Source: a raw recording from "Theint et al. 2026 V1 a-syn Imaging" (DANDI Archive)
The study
Lewy body dementias involve alpha-synuclein aggregates in cortical neurons and impaired visual perception. The authors inject primary visual cortex (V1) of Thy1-jRGECO1a mice with alpha-synuclein pre-formed fibrils, which seed aggregates, or a control solution, and image the awake mice through a cranial window over the following months.

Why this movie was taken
It is one of many recordings of spontaneous or visually evoked activity, not chosen for what it shows. Head-fixed mouse, upper layers of V1, 4 months after injection; fibrils or control is not stated. Two-photon imaging of jRGECO1a, a red calcium indicator that brightens when neurons and their processes fire; it does not report aggregates. Left: fluorescence. Right: dF/F in the same field against each pixel's 30th percentile in this clip, black 0% to white +85%; faint flickering grain is photon noise. By protocol, gratings in one of 8 directions were shown for 1 s with 3 s of gray between; onsets and directions are not in the file. Recorded at 10 Hz, 4 frames averaged, so 0.4 s per frame; a 59.6 s excerpt. Pixels 1.1 µm. Rigidly aligned and smoothed; motion in depth and bleaching are not corrected.

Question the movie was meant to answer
How does cortical alpha-synuclein pathology affect visually evoked neuronal activity in V1?

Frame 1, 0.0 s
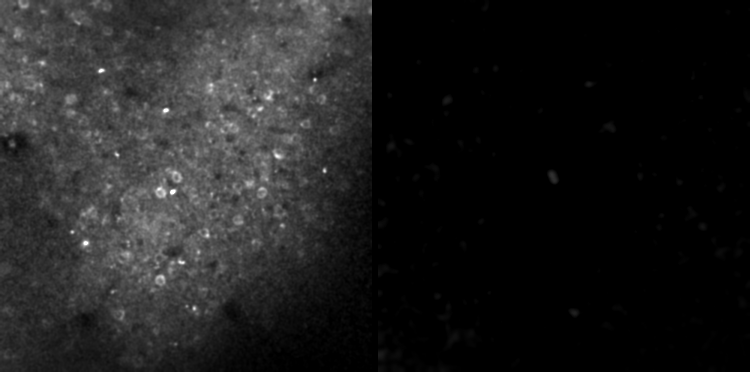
These are upper-layer neurons of V1 in an awake mouse, mostly excitatory pyramidal cells given the Thy1 promoter, caught in a quiet moment. jRGECO1a fills their cytoplasm but is kept out of the nucleus, so somata appear as rings, set in a haze of labelled dendrites and axons (neuropil). Dark gaps are probably blood vessels and unlabelled cells. The small, solid, very bright spots may be jRGECO1a accumulated in lysosomes, which is known in V1 and barely responds to calcium (PMC4846379); they need not be active cells, and they are not evidence of synuclein aggregates.

When a neuron spikes, calcium enters through voltage-gated channels and jRGECO1a brightens within a fraction of a second. Once firing stops it loses half its signal in about 0.1 to 0.2 s in mice of this kind (PMC6181368), or about 0.4 s with viral expression (PMC4846379), so a cell can fade almost completely between two 0.4 s frames. Thalamic and local cortical inputs normally drive V1 cells selectively, so a grating recruits a sparse set tuned to its direction. The experiment asks whether synuclein pathology alters that recruitment; one clip with unknown treatment cannot answer it.

At present nearly all cells sit near baseline. One ring-shaped soma, beside the brightest ring near the centre of the field, is modestly raised, suggesting a small or decaying calcium transient, and a few other spots are barely above noise. The neuropil shows no common rise, so there is no sign of a population response.

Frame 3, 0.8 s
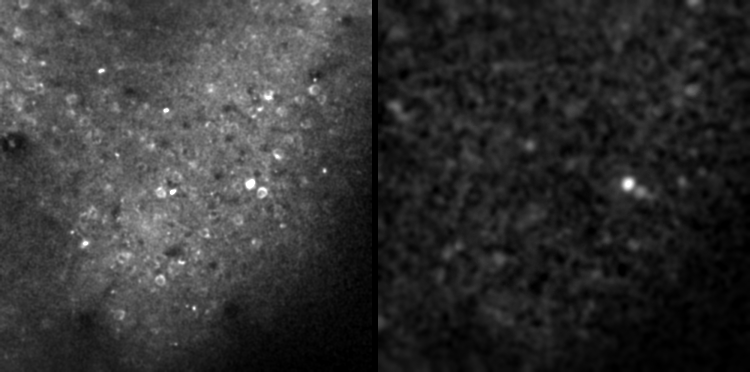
One V1 neuron fired strongly, probably a burst of spikes. Its soma, barely distinguishable at first, reached the top of the dF/F range by 0.4 s and is still there at 0.8 s. Because jRGECO1a fades quickly, that plateau suggests firing continued over several tenths of a second. The adjoining ring-shaped soma brightens more modestly one frame later. It may have fired separately or shared input, but 0.4 s sampling cannot show that one cell drove the other.

The surrounding neuropil also brightens, by roughly a fifth across the field from 0.0 to 0.8 s. The outlines of cells and vessels stay equally sharp, so a shift in depth explains this poorly; shared synaptic and axonal activity recovering from a low is more likely. The soma raised at 0.0 s loses its excess within one frame, as a small transient would. With most somata still quiet, this is sparse firing; whether a grating or spontaneous activity caused it is unknown.

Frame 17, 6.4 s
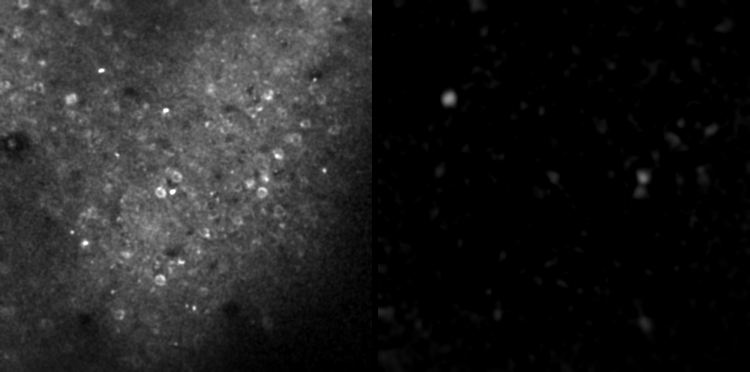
Firing passes from one small set of V1 neurons to another, with no population-wide burst. The first strongly active soma fades by 1.6 s and is modestly bright again at 2.4 to 2.8 s, so it probably spiked again. A soma beside a dark gap near the field's upper right edge is bright from 3.2 to 4.8 s and gone by 5.6 s, far longer than one brief transient, so sustained spiking is likely. At 5.2 to 6.0 s the first cell's ring-shaped neighbour fires strongly, with a far-right soma at 5.6 s, while the first cell stays dim; the two adjoining cells can separate, which weakens the idea of tight coupling at 0.8 s. An upper-left soma is strongest at 6.0 s and already fading at 6.4 s.

Lower-left neuropil brightens by about 15% at 1.2 s and again at 5.2 s, the spacing of the grating cycle, though two rises cannot establish a rhythm. By 6.4 s the neuropil falls to or below baseline almost everywhere. Cell outlines stay as sharp as before, so lower shared input is more likely than a depth shift.

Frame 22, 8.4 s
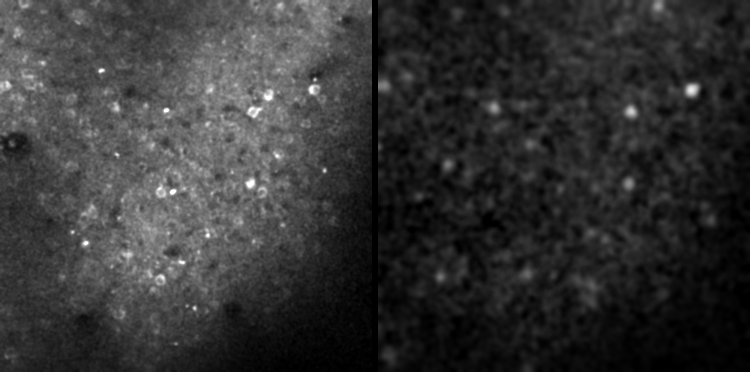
Several V1 neurons are recruited in turn after a brief lull. At 6.8 s no soma stands clear of baseline; the upper-left one fades within one frame, which jRGECO1a's fast decay allows once spiking stops. The upper-right soma beside the dark gap then fires again, bright by 7.6 s and still bright at 8.4 s; its long plateau suggests repeated spikes, and it begins about 4 s after its first appearance, the length of a stimulus cycle. A second cell, right of centre, jumps up at 8.0 s and is already decaying at 8.4 s, as after a short burst, while a third, between these two, rises only at 8.4 s alongside several weaker cells.

Meanwhile the neuropil brightens gradually across most of the field, by about a fifth from 6.8 to 8.4 s. Stronger shared input, from a grating or a change in arousal, could explain both this and the recruitment. The central rings look weaker only because the haze around them brightens, not because they leave focus. One 4 s interval fixes no stimulus time.

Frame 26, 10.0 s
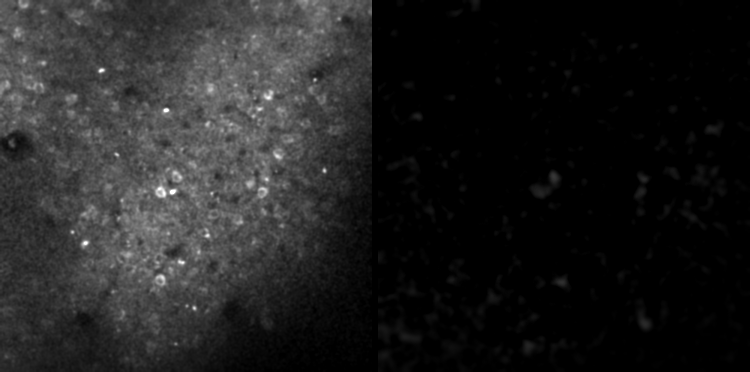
Sparse firing continues to pass between V1 neurons, then gives way to a field-wide low. The upper-right soma holds its plateau to 8.8 s, consistent with continued spiking, and is gone at 9.2 s. The cells right of centre and between the two fade, while an upper-left soma peaks at 8.8 s. At 9.2 s, as lower-left neuropil rises for a third time at a 4 s spacing, other cells light up, including one near the left edge and the ring-shaped neighbour of the right-of-centre cell. That neighbour stays bright at 9.6 s, joined by the far-right soma; the same two fired together at 5.6 s, so they may share input or tuning.

At 10.0 s these signals vanish and the neuropil drops by about a tenth in one frame. jRGECO1a clears fast enough to leave no tail, and cell outlines stay in focus, so an end of shared firing explains this better than a depth shift. Two adjoining central rings stand out because they hold their brightness while the haze around them dims. The low resembles that at 6.4 to 6.8 s, but two dips cannot establish a stimulus rhythm.

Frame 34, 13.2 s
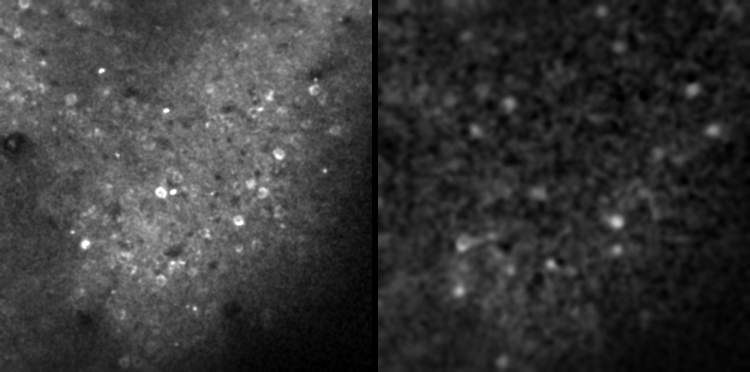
V1 neurons move from a near-silent low to the widest recruitment so far. Neuropil recovers by 10.4 s while most somata stay quiet, except one ring near the right edge that fires strongly at 10.8 s. The upper-right soma beside the dark gap flickers at 11.2 s, fires strongly by 12.0 s, is still bright at 12.8 s and has partly decayed at 13.2 s. This is its third sustained bout, each about 4 s after the last, which suggests visual driving. A soma below and right of centre appears at 12.8 s and has faded by 13.2 s, when a different nearby cell lights up.

At 13.2 s about ten scattered somata rise together with the neuropil, most at the lower left and again 4 s after the last rise, as shared visual or arousal-related input could produce. But two rings near and below the centre fade as others sharpen, so a depth shift probably adds to it. One lower-left signal carries a short process, probably a dendrite filled with calcium or brought into focus. It sits at a solid bright spot that now looks like a rounded soma, so my lysosome suggestion may not fit that spot.

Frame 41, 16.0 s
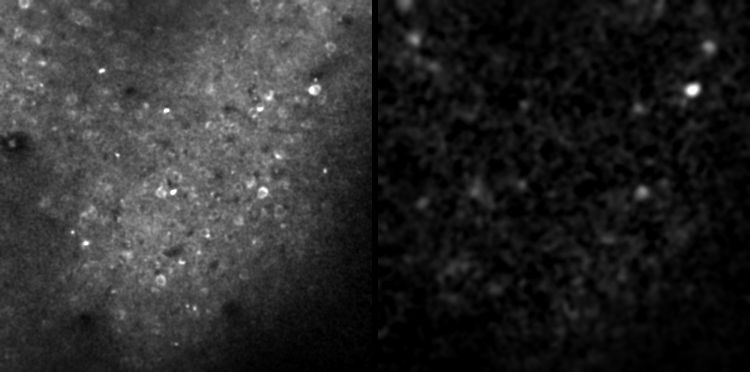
The broad rise in V1 activity comes in two waves before sparse firing returns. Somata and neuropil stay raised at 13.6 s and drop together at 14.0 s, but lower-left neuropil climbs again to about a fifth above its usual level at 14.8 s, between the 4 s cycles, so some of this is probably spontaneous or arousal-related. The upper neuropil stays dim at 14.4 s while the lower rises, which fits input concentrated in one part of the field. A lower soma is bright at 14.0 s and much weaker by 14.4 s, as a brief burst would be with this fast indicator; slight defocus around 13.6 s leaves some room for tissue movement.

A soma near the left edge fires from 14.8 s, peaks at 15.2 s and is nearly gone at 16.0 s. The upper-right soma beside the dark gap fires again, jumping at 15.6 s and holding at 16.0 s. This is its fourth bout at about 4 s spacing, so locking to the stimulus cycle is now likely.

At 13.6 s the lower-left signal forms a ring around its solid spot, and only the spot remains prominent afterward. The spot may therefore be a lysosomal deposit within or overlying a soma, reviving my first suggestion.

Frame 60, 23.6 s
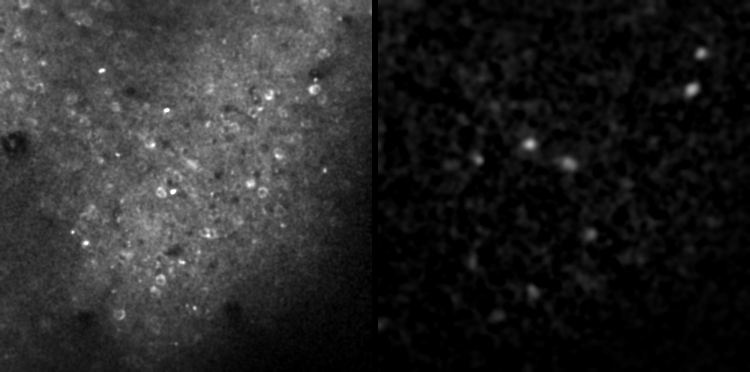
V1 activity repeats a roughly 4 s sequence, which strengthens the case for locking to the grating cycle. The upper-right soma beside the dark gap, active near 4, 8, 12 and 16 s, is bright again from 19.6 to 20.8 s and from 23.2 s. The ring-shaped neighbour of the right-of-centre cell peaks at 17.2 and 21.2 s, as lower-left neuropil rises, about 1 s after the upper-right soma's bouts are under way. At 17.2 s the far-right soma fires with it, as at 5.6 and 9.6 s, which suggests shared tuning. Field-wide lows follow near 18.8 and 22.4 s, in step with those at 6.8 and 10.0 s, so the rhythm I could not establish from two dips now looks well supported.

Other cells change between cycles: an upper-left pair is active at 20.0 s but not at 23.6 s, when two somata near the centre light up instead. Direction-selective neurons meeting different gratings would do this, though trial-to-trial variability could too.

The lows silence somata and neuropil together, but cell outlines stay in focus and the solid spots keep their brightness. A depth shift or light absorption by blood therefore explains them poorly; shared firing itself probably falls. Without stimulus onsets, neither visual driving nor tuning is proven.

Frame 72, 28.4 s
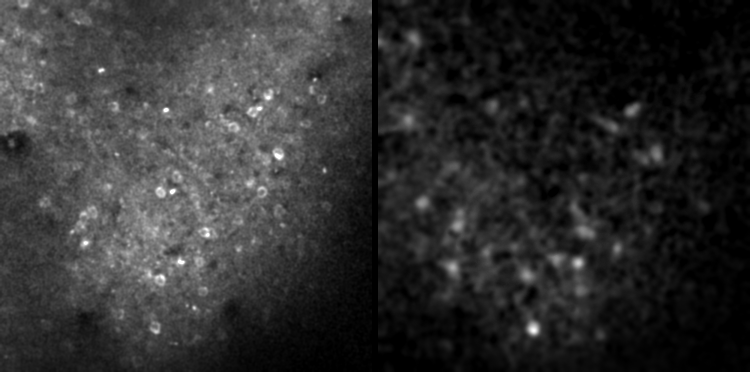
V1 runs through another cycle of roughly 4 s, ending in a broad recruitment that resembles the one at 13.2 s. The upper-right soma beside the dark gap peaks around 24.4 s, is faint at 25.2 s and silent at 26.0 s, then is active again from 26.8 to 27.6 s, a seventh bout that strengthens the rhythm. The neuropil rises at 25.2 s, when the lower-left soma at the solid spot also brightens, dips slightly at 26.4 to 26.8 s, and climbs again, mainly in the lower half. The right-of-centre cell fires strongly at 24.4 s, but its ring-shaped neighbour does not repeat its earlier peaks. A mixture of repeating and changing cells fits tuned responses to different gratings, though it also fits trial-to-trial variability.

At 26.8 s an upper-left and a central soma fire strongly while the neuropil is low, so those transients are unlikely to be mere haze. By 28.4 s many lower somata and some short processes are raised. Several rings sharpen as the upper-right soma fades to a faint ring, and cell outlines begin to depart from their usual picture, so tissue movement probably inflates this apparent recruitment.

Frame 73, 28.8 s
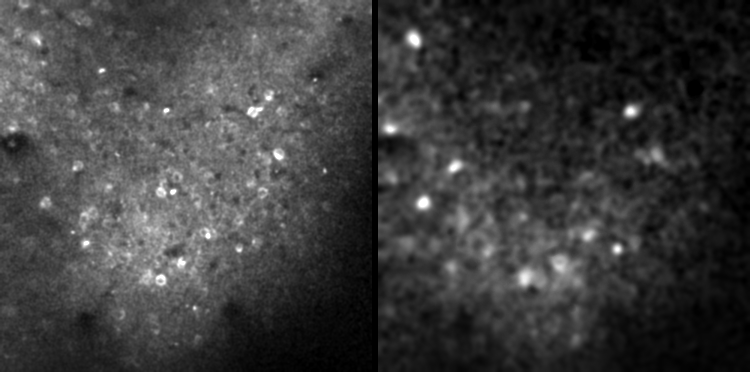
The active set of V1 neurons changes within one frame, through firing with some tissue movement. A left-side soma and an upper-left soma, both modestly raised at 28.4 s, brighten strongly at 28.8 s, as continued spiking would produce. A third soma, between them in height, appears abruptly and could have fired a burst or moved into the imaging plane.

The lowest soma, brightest at 28.4 s, loses its signal and ring by 28.8 s. jRGECO1a can clear most of its signal in 0.4 s, and a dim resting cell would sink into the haze, so a burst that stopped would look much like a cell leaving focus. Cell outlines match their usual picture slightly less well than before, so part of the lower recruitment at 28.4 s may still be refocusing. The bright patch beside the left vessel may also reflect a shifting edge.

The lower neuropil rises further, to more than a quarter above its usual level and at the expected point of the 4 s cycle, which favours shared synaptic input.

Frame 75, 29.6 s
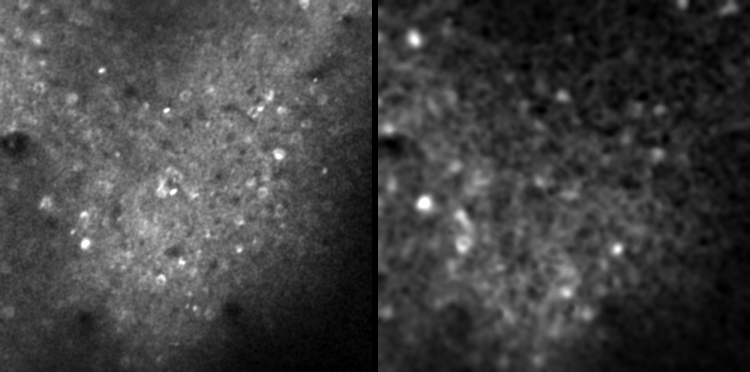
V1's shared signal reaches the highest level so far while two neurons sustain their calcium signal and the imaged plane shifts around them. The left-side and upper-left somata stay bright through 29.6 s, so continued spiking is more likely than a single brief burst, and their persistence as neighbouring cells vanish makes refocusing a poor explanation for them. The soma between them, unresolved at 28.8 s, loses its ring by 29.2 s; it may have stopped firing or left the plane.

The neuropil peaks at 29.2 s, about 40% above its usual level at the lower left, and partly fades by 29.6 s. The timing continues the rises every 4 s, so shared visual input is likely. The rings are visibly blurred in these two frames, however, so the tissue really moved in depth. A bout of running or arousal could do both: locomotion increases V1 responses in mice (PMC3661981). That is a guess, since behaviour is not recorded here.

At 29.6 s the lower-left ring and an adjoining elongated process reappear around the solid spot, as near 13 s and at 25.2 s; firing at the same phase of the cycle or a soma re-entering focus could explain this.

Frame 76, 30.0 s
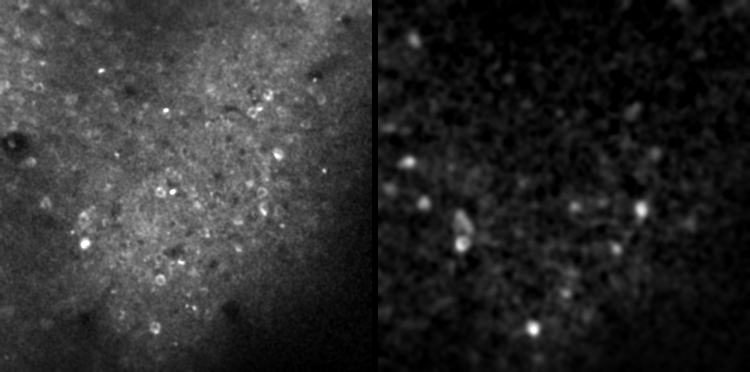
V1's surge of shared signal ends within one frame while a few somata remain raised. The neuropil falls almost everywhere at 30.0 s but only back to about its usual level, so this is the close of the large response at 29.2 s rather than a true low like those near 18.8 and 22.4 s. Synaptic input dropping after a grating would do this; rings and the left vessel's edge also sharpen, so the tissue is returning toward its usual depth at the same time and adds to the change.

The left-side and upper-left somata dim but stay above baseline, as weaker continued firing would produce. Three others appear abruptly: one below the left vessel, one right of centre and one near the bottom. They may have fired, but the bottom cell, probably the one lost at 28.8 s, returns as a complete ring while the plane is settling, so refocusing is also possible.

The elongated lower-left process now opens into a ring-like outline, so it may be the edge of a second soma rather than the dendrite I suggested.

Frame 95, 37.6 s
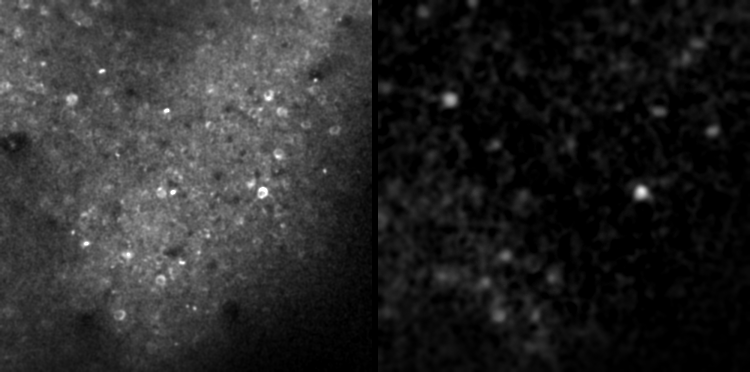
V1 returns to sparse, shifting firing after the surge. Shared signal falls to a real low at 31.2 s, with only weak remnants in a left soma and the bottom cell. The lower neuropil then recovers from 32.4 to 33.2 s, when one ring in the upper-right cluster is bright, and the whole field is at its lowest of this interval at 34.0 to 34.4 s with almost nothing active. At 35.2 s the soma beside the upper-right dark gap, the repeatedly active one, fires strongly and holds to 36.0 s, having been nearly silent in the cycle before.

At 36.4 s an upper-left and a left-of-centre soma are bright against low neuropil, so haze cannot explain them. The upper-left cell is still bright at 37.6 s, suggesting repeated spikes, while the other is gone. The ring-shaped neighbour of the right-of-centre cell now fires strongly as lower-left neuropil rises, peaking at 37.2 s, and the far-right soma fires with it, as at 17.2 s and a multiple of 4 s later.

The dip at 36.4 s falls off the cycle but is shallow; the deep low at 34 s and the lower-left rises at 33.2 and 37.2 s keep the regular timing. The rhythm therefore survives the movement near 29 s.

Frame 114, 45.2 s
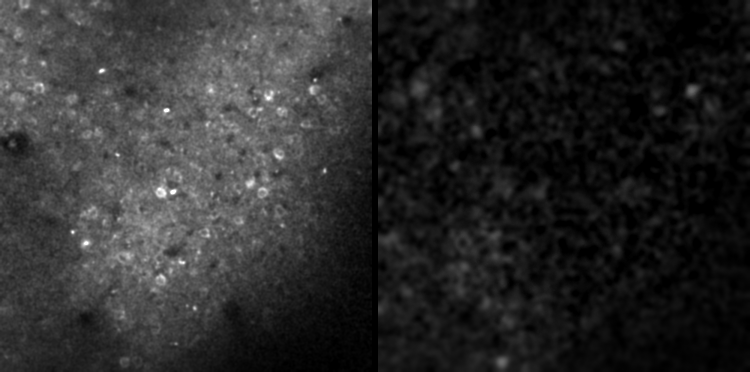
V1 continues its roughly 4 s sequence. Lower-left neuropil is high at 37.6, 41.2 and 45.2 s, continuing the rises near 17.2, 21.2, 25.2, 29.2 and 33.2 s, with lows near 38.0 to 38.4 and 42.4 to 42.8 s. Shared visual input remains a good explanation for the rhythm.

The upper-right soma beside the dark gap is bright at 38.8 to 40.4 and 44.0 s, ahead of the neuropil rises. If gratings of different directions drive it, it is broadly tuned or responds to stimulus change itself.

At 42.8 s nearly the whole field is below baseline, yet many rings remain sharp and the brightest solid spots hold their brightness. Defocus or absorption by blood, which would dim those spots too, therefore explains this poorly, and lower shared activity is more likely. By 44.0 s several scattered somata, including the right-of-centre cell, are strongly active over modest neuropil, which favours spiking. Most have faded by 45.2 s, as clearance after short bursts would allow, while a soma near the bottom edge appears, either firing or entering focus.

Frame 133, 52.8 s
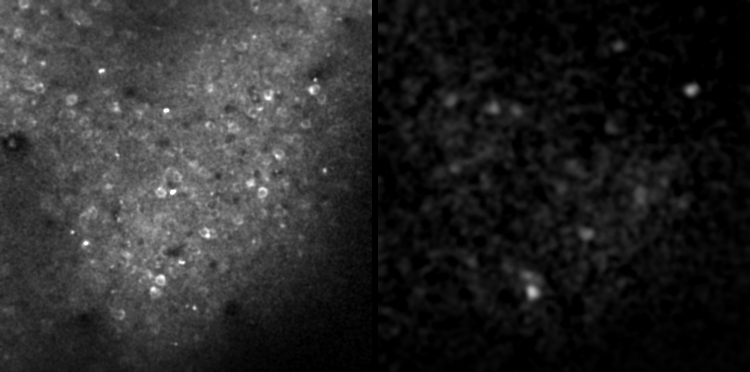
V1 continues to pass sparse firing between neurons while the shared rhythm persists. Lower-left neuropil rises from 48.8 s to a peak at 49.2 s between field-wide lows at 46.8 and 50.0 s, extending the roughly 4 s sequence. A modest diffuse rise at 52.8 s may begin the next. The upper-right soma beside the dark gap is very bright from 48.0 to 48.8 s and again from 51.6 to 52.4 s, still raised at 52.8 s, at the phase of its earlier bouts.

The right-of-centre cell is bright over very low neuropil at 46.4 s and stronger at 50.4 s, about half a cycle off its peaks near 8, 24.4 and 44 s, yet it also signals at 48.0 and 52.0 s at the earlier phase. It may respond at two points in the cycle, such as onset and offset, or mix visual with spontaneous spikes. Several scattered somata join it at 50.4 s and most are gone by 51.6 s. A lower soma signals at intervals from 47.6 to 52.8 s while its adjoining ring remains visible; repeated bursts would explain that, though small refocusing cannot be excluded.

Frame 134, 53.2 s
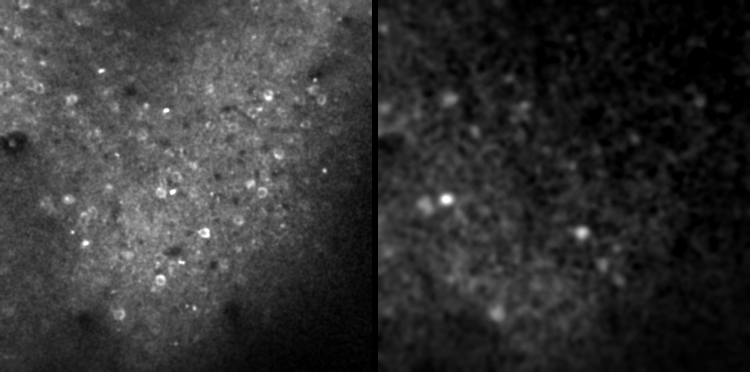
V1's active set turns over within one frame, as the shared signal shifts toward the lower left. Neuropil there rises to about a fifth above its usual level at 53.2 s, so the weak rise at 52.8 s was probably the start of the usual lower-left phase, extending the roughly 4 s sequence. Shared visual input remains a good explanation.

The clearest firing is in a soma below and right of centre: its ring was already in focus and modestly raised, and now brightens strongly, as further spikes would produce. A left-side soma reaches the top of the dF/F range from almost nothing, with a fainter neighbour beside it; the rings and vessels around them stay in focus, so a burst is the simpler explanation.

The lower soma and the upper-right soma beside the dark gap lose their signals as the others rise. The upper-right cell falls to about a fifth in one frame, which jRGECO1a's fast decay allows, so one group appears to stop firing as the next begins. The lower soma's adjoining ring stays sharp, so its own loss needs no movement either.

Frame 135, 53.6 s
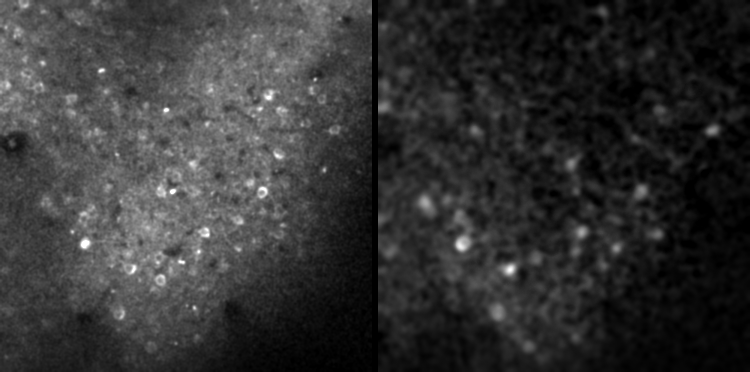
Another rapid turnover in V1's active set follows, still near the peak of the lower-left rise. The left-side soma that reached the top of the range at 53.2 s loses its signal and outline by 53.6 s. With this fast indicator a brief burst can fade that quickly, and the cell would then sink into the surrounding haze, so its loss does not require movement. Its fainter neighbour persists and slightly brightens, which fits continued firing. The soma below and right of centre keeps a dimmer signal, as clearance after its burst would produce.

The lower-left solid spot again becomes a rounded soma with a ring-shaped signal, as near 13.6, 25.2 and 29.6 s. Each appearance falls at nearly the same point of the 4 s cycle as the neuropil rises, while neighbouring rings stay in focus at 53.6 s, so a visual response of this cell is likely. Other somata, including one to the right of this cell and one at the far right, appear abruptly and probably fired too, though a small depth shift cannot be excluded for each.

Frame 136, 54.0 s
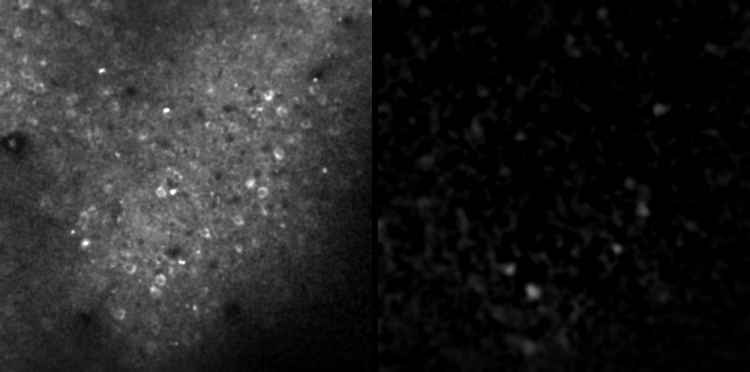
V1's shared signal collapses within 0.4 s, ending the lower-left rise at about the expected point in the roughly 4 s sequence. Mean signal drops by about an eighth, to below its usual level. Rings beside the central solid spot stand out against the dimmer haze, but the tissue outlines match their usual picture, so synaptic input dropping after a grating explains the fall better than a depth shift. The left-side and far-right somata lose nearly all their signal, as fast calcium clearance allows once firing ends.

The lower-left soma also loses its ring, leaving the solid spot, with less than a tenth of its signal above baseline left; this fits the end of a brief response at its usual phase. The cell to its right is dimmer but still raised, as partial calcium clearance would leave it.

Against the low neuropil, the lower soma lost at 53.2 s returns with its outline beside its persistent neighbour. Fresh spiking is the simpler explanation while that neighbour stays sharp throughout, though a small local shift remains possible.

